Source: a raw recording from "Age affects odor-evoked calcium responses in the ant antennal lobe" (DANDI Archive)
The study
The authors image calcium in the antennal lobe of living clonal raider ants (Ooceraea biroi) given five general odorants, two alarm pheromones or paraffin oil solvent, at 3% or 48%. Ants are about two weeks old (nurse-like) or two months old (forager-like); the collection was made to ask whether odour coding differs between these ages.

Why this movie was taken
It is one trial of many, from an 18-day-old worker (young group) given 48% 4-methyl-3-heptanone, an alarm pheromone, triggered from 2.4 to 7.4 s. GCaMP6s in Orco-positive olfactory sensory neurons reports calcium in their axons in the glomeruli. Right antennal lobe; up is lateral, right anterior, though the picture may be rotated or mirrored. Top row: mean of 4 planes 25-70 µm deep; bottom row: mean of 4 planes 85-130 µm deep. Left: fluorescence, contrast set per row. Right: dF/F against the first 3 volumes (dark grey none, brighter a rise, black a fall). Two-photon, 40 volumes 1.21 s apart, 0 to 47.18 s; 0.385 µm per pixel. Only 8 of 33 planes are used, so some glomeruli are missed. Planes are aligned in x and y only: depth shifts can cause flicker or lobe-wide mottling, and bleaching slow dimming.

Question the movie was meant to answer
Does calcium in the glomeruli change around the pheromone stimulus and, if so, where, when and for how long, as distinct from motion or bleaching?

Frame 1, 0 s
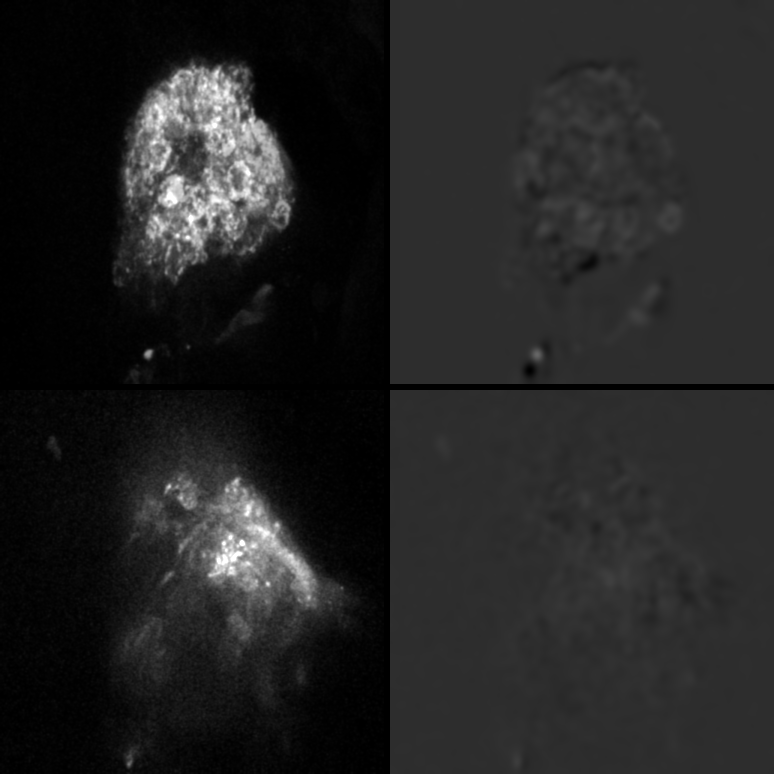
The antennal lobe is at rest, about 2.4 s before the pheromone arrives. Orco-positive sensory neurons send axons from the antenna into this lobe, where, as known from other insects, those sharing a receptor converge on common glomeruli and synapse onto projection neurons and local interneurons. An odorant that opens receptor-Orco channels makes these neurons spike; calcium enters their terminals and GCaMP6s brightens. The trial asks which glomeruli 4-methyl-3-heptanone recruits, and for how long. Earlier work in this ant found that alarm pheromones activate only a few glomeruli.

In the shallower planes, axons fill tightly packed glomeruli, several with a bright rim around a dimmer core, probably because terminals crowd the shell while unlabelled dendrites occupy the centre. In the deeper planes, a bright band along one flank is probably an incoming axon bundle, beside a cluster of punctate, bright endings. One shallow glomerulus is especially bright, but resting brightness also reflects axon density and reporter expression, so it need not be active.

The dF/F is near zero, partly by construction because this volume belongs to the baseline. Neighbouring bright and dark spots, even outside the lobe, suggest slight movement rather than calcium, so no glomerulus shows a convincing response yet.

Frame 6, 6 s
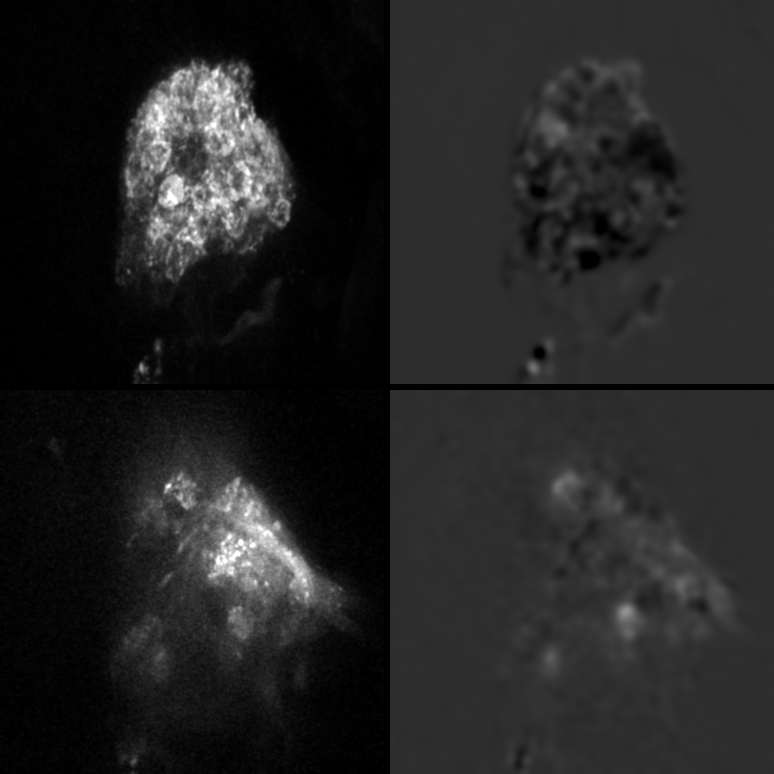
A few glomeruli have begun responding to the pheromone, with calcium rising in their sensory axon terminals. In the deeper planes, a compact glomerulus just medial to the punctate cluster and a smaller one farther medial and posterior show little at about 4 s, brighten faintly at 5 s and by 6 s are each about half brighter than at rest. Bright spots outside the lobe at the same depth have not changed by then, so movement is a poor explanation. A shallow patch near the posterior-lateral edge, probably another glomerulus, rises by about a quarter on the same course. The lag after the trigger probably combines odour delivery, GCaMP6s kinetics and volume sampling.

The deep lateral glomerulus and axon band brighten too, but they already flickered before the odour, so movement may contribute. The shallow falls are of two kinds. The medial one was present by the trigger, and structures outside the lobe shift too, so a depth change is likely there. The anterior-lateral shoulder and a small oval beside the brightest glomerulus darken as compact areas from about the trigger onward. Odours can suppress the basal firing of olfactory neurons, as in flies (PMC5676773), but displacement is not excluded. So far the pattern looks sparse, consistent with earlier work; persistence will test it.

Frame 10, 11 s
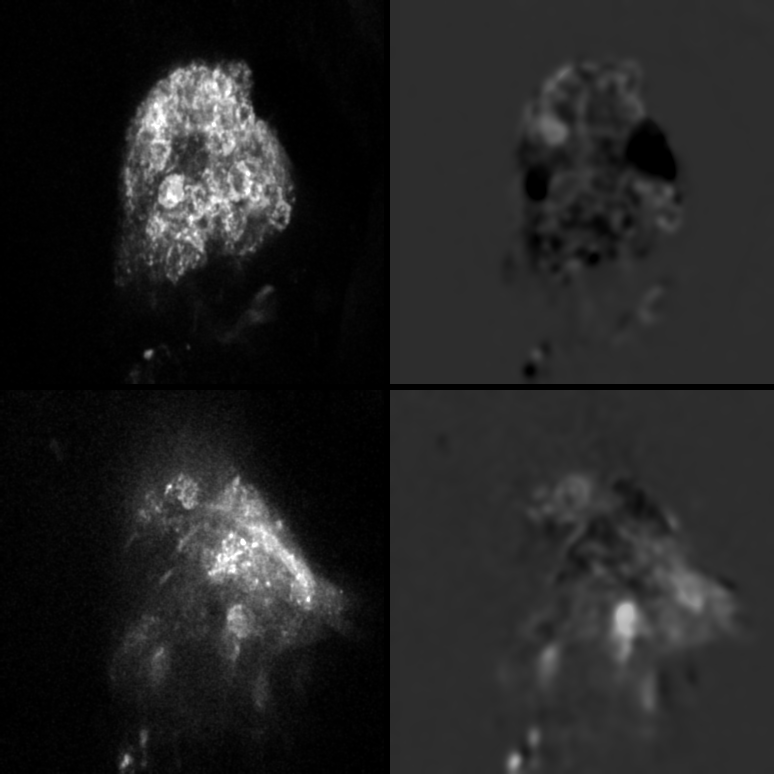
Calcium in the sensory terminals of several glomeruli goes on rising through and beyond the pheromone pulse. At 11 s, about 3.6 s after the trigger ends, the compact deep glomerulus is at least twice its resting brightness and the smaller posterior one about 80% above rest, while the shallow posterior-lateral patch has levelled off at about a third above rest. Lingering odour, continued receptor-neuron firing and slow GCaMP6s decay could all delay the peak, so a late peak does not count against a response.

Depth drift probably adds to the compact glomerulus. It gains a medial tail, another streak emerges anteriorly and medially by 8 to 10 s, and spots outside the lobe brighten with them. The anterior axon region brightens as the deep lateral glomerulus fades to a ring. The smaller posterior glomerulus and the shallow patch climb more smoothly, which makes them the cleaner responses.

The anterior-lateral shoulder and the oval beside the brightest glomerulus fall to about 30% below rest, with sharp borders, while the lobe as a whole loses about 5%. A second trial of this pheromone in the same ant repeats both falls, whereas 3-hexanone does not lower the shoulder around its pulse. Suppressed firing is therefore plausible, although a displacement that recurs in each pheromone trial is not excluded.

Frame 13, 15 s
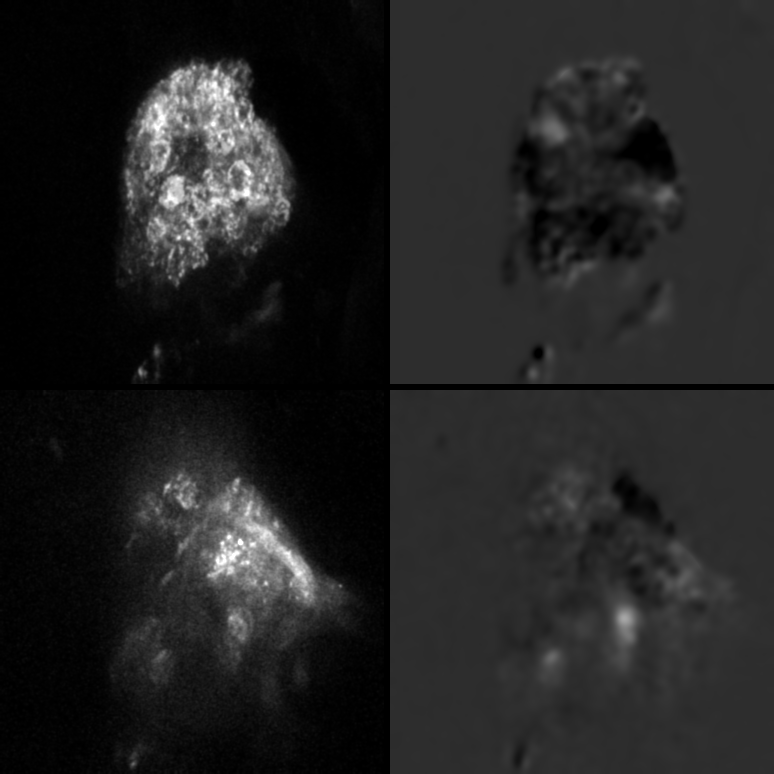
The compact deep glomerulus keeps most of its signal through 13 s and then fades sharply by 15 s, about 7 s after the pheromone trigger ends, though it stays well above baseline. Its axon terminals may be clearing calcium as odour leaves and receptor neurons stop firing. However, the raw signal changes from a filled body to a ring around a dim core within about one volume, while the axon region turns mottled and structures outside the lobe shift. A new depth through the same glomerulus could therefore explain part of the drop. The anterior-medial streak fades through 13 s and is gone by 15 s together with the spots outside the lobe, so it was probably drift.

The smaller posterior glomerulus shows no such step: it declines gradually, from about 80% above rest at 11 s to just over 50% at 15 s, as expected when calcium clears slowly from its terminals. The shallow posterior-lateral patch hardly dims, holding a little over a quarter above rest.

In the shallower planes, falls spread across much of the medial half. Lobe-wide inhibition is possible, but their sudden spread alongside this movement favours displacement. The compact shoulder fall persists unchanged through that movement, so it may have a separate cause.

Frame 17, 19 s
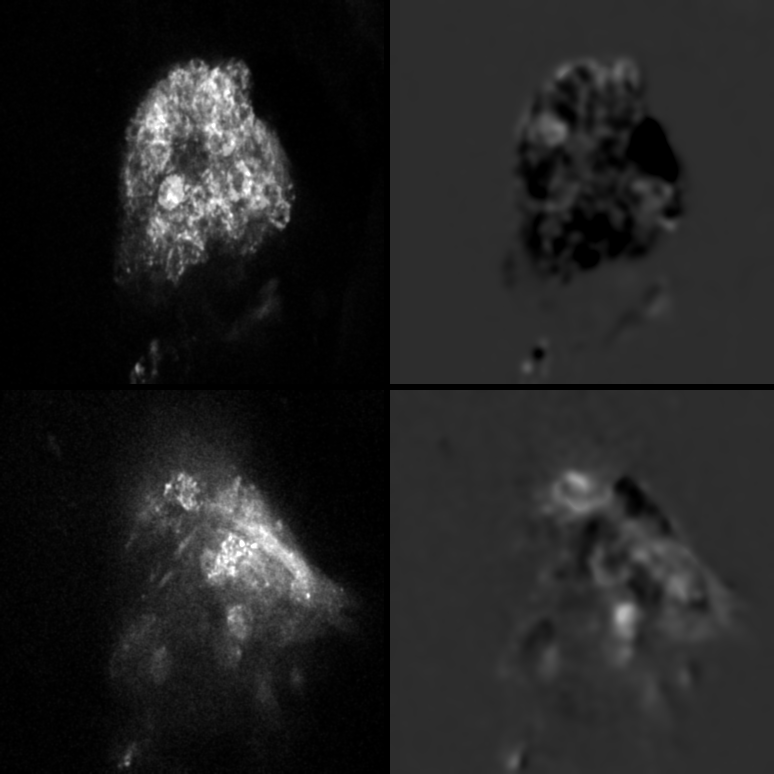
Calcium in the compact deep glomerulus may still be elevated about 12 s after the pheromone trigger ended, because its axon terminals hold a reduced but clear signal from 15 to 19 s rather than continuing to fade. Residual odour or prolonged receptor-neuron firing could sustain this, but so could a different depth through the same glomerulus. The sharp drop at 15 s should therefore not be read as the end of a response.

The smaller posterior glomerulus gives a clearer time course. It gains a dark flank, but its own signal keeps declining smoothly, to a little under half its peak by 19 s, which fits slow calcium clearance. The shallow posterior-lateral patch also persists, about a quarter above rest.

The deep lateral glomerulus brightens abruptly at 17 s and becomes a ring by 19 s, while the axon band broadens and the punctate cluster gains a curved edge. A late odour response is possible, but rises confined to outlines, beside persistent falls, suggest tissue displacement.

In the shallower planes, falls deepen across the lobe and glomerular rims lose definition. That favours depth change over widespread inhibition, with bleaching perhaps contributing. The shoulder deepens too, to nearly 40% below rest, well beyond the lobe's mean loss of about 10%.

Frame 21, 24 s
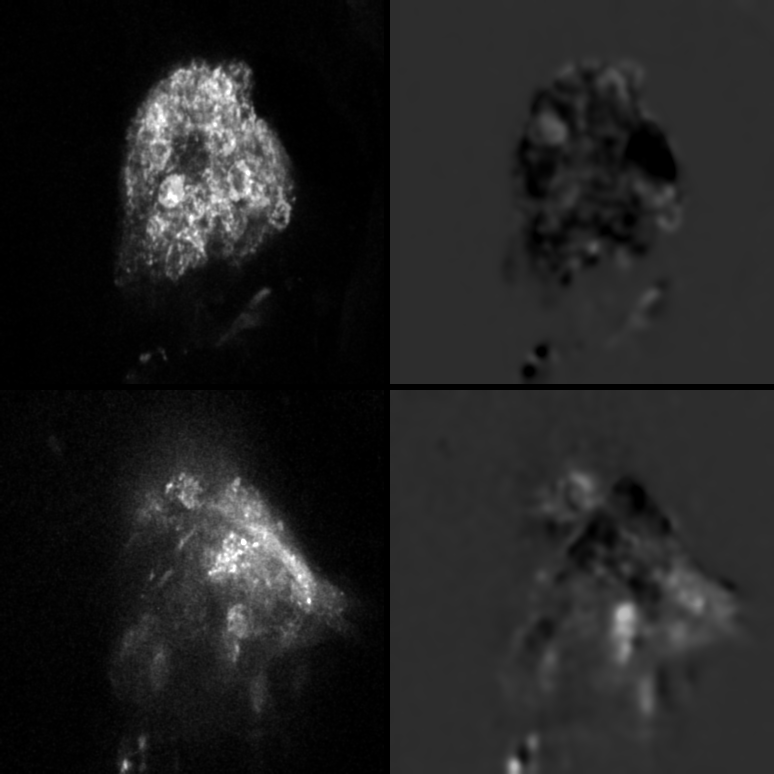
Repeated depth shifts now explain most of the fast change across this lobe, rather than new sensory-neuron activity. The shallow falls ease at 21 s, deepen at 22 to 23 s and ease again at 24 s. When they ease, a strand outside the lobe sharpens and spots at its posterior-medial side darken. Widespread inhibition of axon terminals would not be expected to switch in step with non-glomerular tissue.

The compact deep glomerulus dims slightly at 21 s but is bright again by 24 s, about 17 s after the pheromone trigger ended. Its terminals could still hold calcium, but its medial tail strengthens and the anterior-medial streak returns, which points to displacement contributing. The deep lateral ring weakens, while rises in the axon region shift anteriorly and the punctate cluster falls, again more like movement than firing.

Two slower signals ride through these swings. The shallow posterior-lateral patch sinks gently, from about a quarter to a sixth above rest between 19 and 24 s, and the smaller posterior glomerulus stays roughly a third above rest. Neither follows the streak or the outside spots from volume to volume, so residual calcium is their likelier source.

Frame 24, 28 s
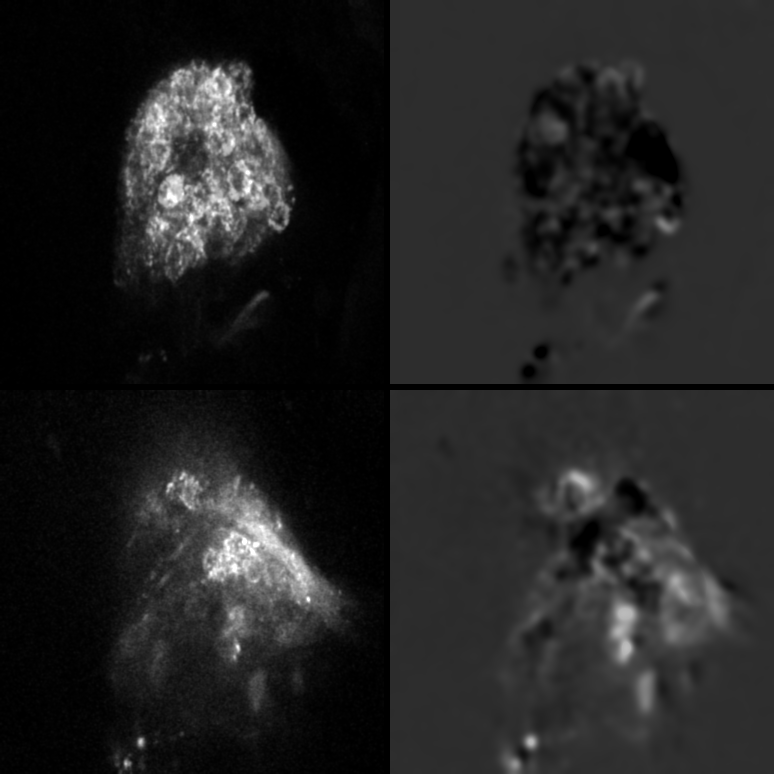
The lobe seems to be moving in and out of the imaged depth, so the signal in the compact deep glomerulus now says little about firing in its sensory axons. At 25 s this glomerulus dims, the anterior-medial streak almost disappears and the anterior axon region loses its rise, together with bright spots outside the lobe. All recover by 27 to 28 s. A new burst of pheromone-driven firing about 20 s after the trigger ended would not be expected to bring back non-glomerular structures in step.

By 28 s the medial tail is brighter relative to rest than the glomerulus itself, and raw fluorescence breaks into a dim body with bright puncta at its medial end. Different axon terminals are probably being sampled. The axon region and deep lateral glomerulus also brighten mainly along outlines, again favouring displacement.

The shallow posterior-lateral patch holds at about an eighth above rest from 25 to 28 s, and the smaller posterior glomerulus at about a quarter, although its outline blurs into a streak. Their steadiness while the compact glomerulus halves and doubles fits slow calcium clearance better than depth change.

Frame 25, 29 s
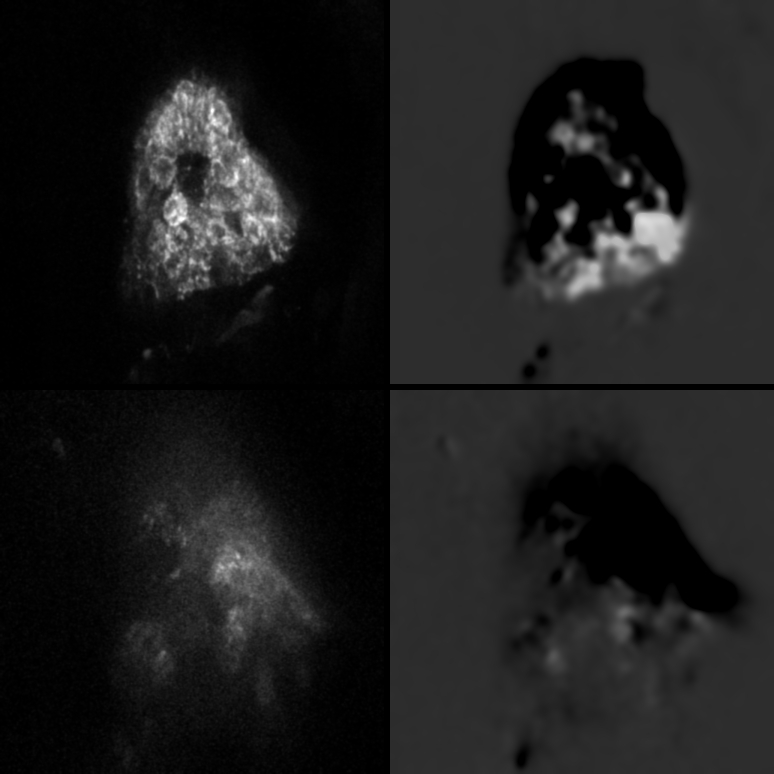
The whole antennal lobe has abruptly shifted within about one volume, most likely because the ant moved or its brain was pulled by muscle or haemolymph pressure. This is not a wave of sensory-neuron firing. In the shallower planes, the brightest glomerulus, the dark unlabelled gap beside it and both lobe edges all move about 7 µm medially together. The strong rise along the medial-anterior margin and the fall around the lateral margin therefore mark axon terminals entering and leaving the places used for the baseline.

Depth has changed too: glomerular outlines differ, and in the deeper planes the axon band and punctate cluster dim sharply, the deep lateral glomerulus is lost, and puncta outside the lobe fade. A simultaneous calcium drop would not remove them all.

The compact deep glomerulus loses most of its rise, but this cannot date the end of its response. The remaining shallow posterior-lateral rise now probably overlies different tissue, so the patch's calcium cannot be followed in this volume; its earlier slow decline still stands. Whether the pheromone provoked the movement cannot be told, about 22 s after its trigger ended.

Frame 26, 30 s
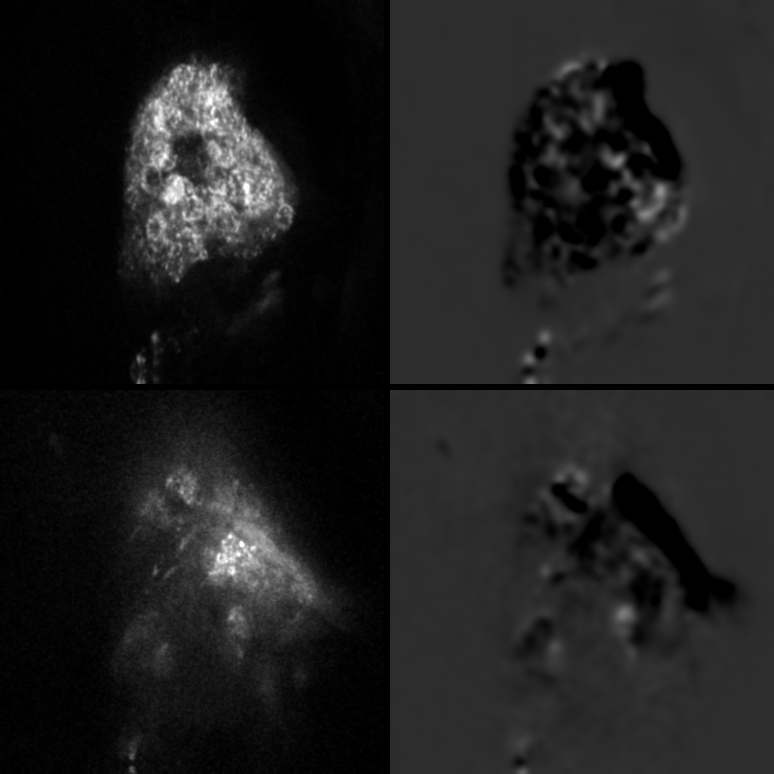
The antennal lobe is springing back laterally after its sudden displacement, which confirms that the changes at 29 s were mostly mechanical. In the shallower planes, the brightest glomerulus and the unlabelled gap beside it return laterally together, and the strong medial-anterior rise shrinks to patches and a curved rim within about one volume. Calcium clearance from axon terminals would not also carry the whole lobe back.

In the deeper planes, the axon band, punctate cluster and deep lateral glomerulus reappear, together with puncta outside the lobe, so their earlier loss was not a collapse of sensory-neuron firing. Recovery is incomplete: falls remain along the anterior-lateral shoulder and outer axon band, and the mosaic of small falls and rises suggests that glomerular rims and cores are still offset from baseline.

The compact deep glomerulus keeps a modest rise, possibly residual calcium but equally a lasting depth offset. The shallow posterior-lateral patch is lost in the mosaic, so this volume cannot show whether its terminals still hold calcium.

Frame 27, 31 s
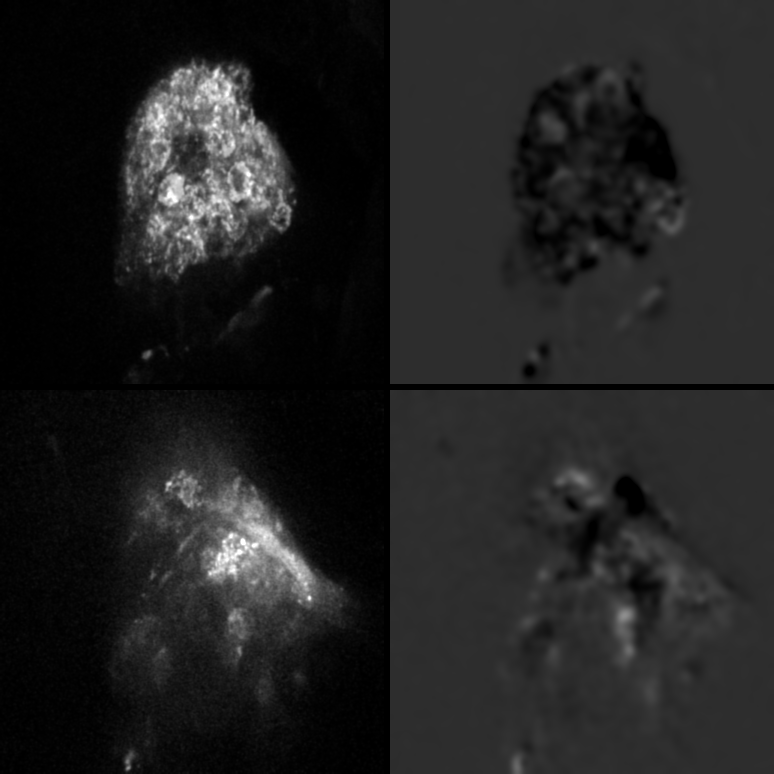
The antennal lobe continues its mechanical recovery, its sensory axons settling back toward the depth sampled before the displacement. In the deeper planes, the axon band regains a sharp, continuous course, and the long fall along its outer side shrinks within about one volume to a small lateral patch. In the shallower planes, falls ease across the lobe and a rimmed anterior glomerulus becomes distinct again, although the anterior-lateral shoulder stays low. Simultaneous recovery of so many axon terminals fits returning tissue better than renewed odour-driven firing, about 24 s after the pheromone trigger ended.

The compact deep glomerulus also regains its medial tail, and a faint anterior-medial streak returns, while the strand outside the lobe sharpens and nearby puncta change. That pairing was seen during earlier depth shifts, so this rise is probably positional, though residual calcium cannot be excluded. The deep lateral glomerulus brightens mainly along its lateral rim, again suggesting offset.

The shallow posterior-lateral patch reappears in its former place and shape, slightly above rest while its surroundings are below, so the displacement had only hidden it. Slow calcium clearance from its terminals is the simplest explanation for this weaker, lasting rise.

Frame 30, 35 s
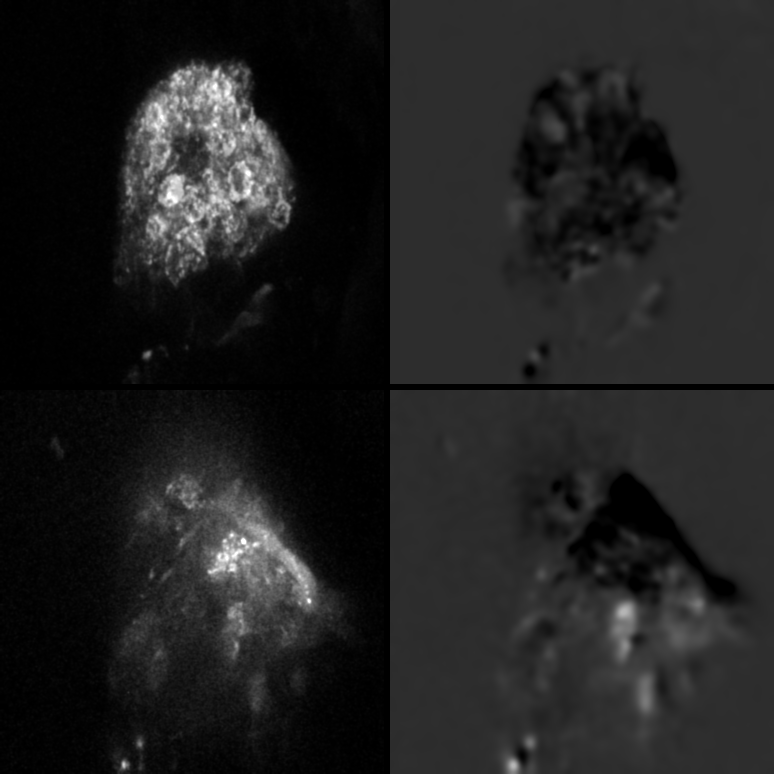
The antennal lobe's recovery did not hold: after a fairly steady spell from 31 to 34 s, its deeper tissue shifts abruptly again by 35 s. The axon band narrows and its outer side falls steeply, while the punctate cluster separates into discrete bright endings with less haze around them, and the deep lateral glomerulus loses its rim-like rise. Axons probably moved inward or to another depth, because a calcium drop would not also redraw their outlines.

The compact deep glomerulus dims slightly at 34 s, then brightens together with its tail at 35 s, about 28 s after the pheromone trigger ended. Renewed firing cannot be excluded, but the anterior-medial streak strengthens in the same volume, and puncta and a strand outside the lobe change shape too. Displacement therefore explains the rise better.

The shallower planes move less: falls deepen at 34 s and partly ease at 35 s, and the anterior-lateral shoulder stays low. No new glomerulus joins the response candidates.

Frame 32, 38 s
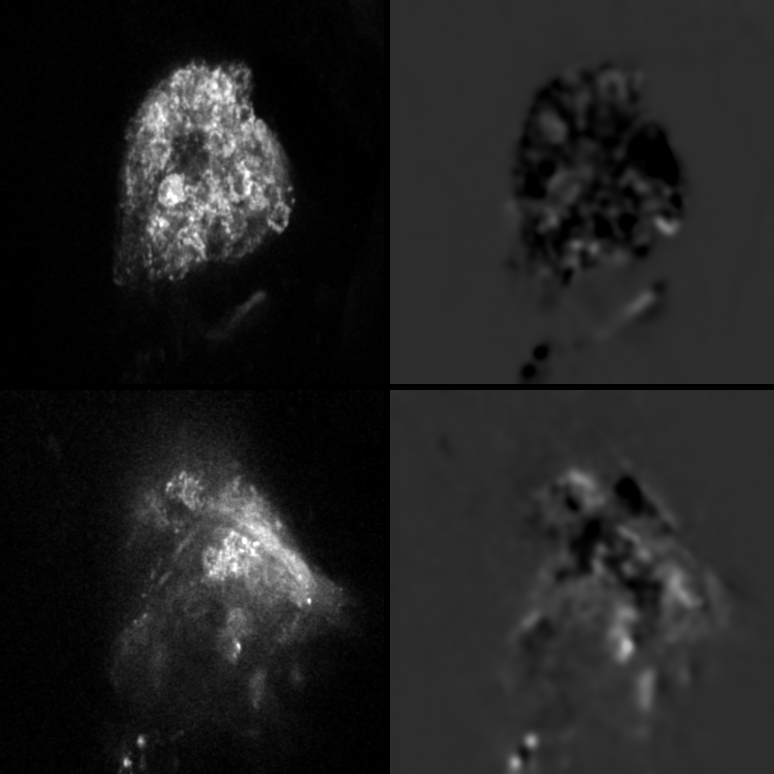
The antennal lobe is rebounding from its 35 s displacement, so different sensory-axon terminals are again being sampled in the deeper planes. The deep fall along the axon band's outer side narrows at 36 s and by 38 s is mostly confined to its lateral end. Meanwhile the band broadens, the punctate cluster fills out and the deep lateral glomerulus regains its raised lateral rim.

The compact deep glomerulus dims in its body at 36 s, and by 38 s its strongest rise lies in the medial tail, where raw fluorescence shows a bright punctum. A similar picture appeared at 28 s, so the tissue has probably returned to a similar depth. Calcium clearing from the body about 30 s after the trigger cannot be excluded, but it would not explain the changed outlines.

The shallower tissue moves differently: a fall briefly runs along the anterior-lateral edge at 36 s, then retreats to the shoulder as glomerular rims blur. The smaller posterior glomerulus is now close to its resting level and the shallow posterior-lateral patch only slightly above it, so calcium in both has probably almost cleared. No new odour response is convincing.

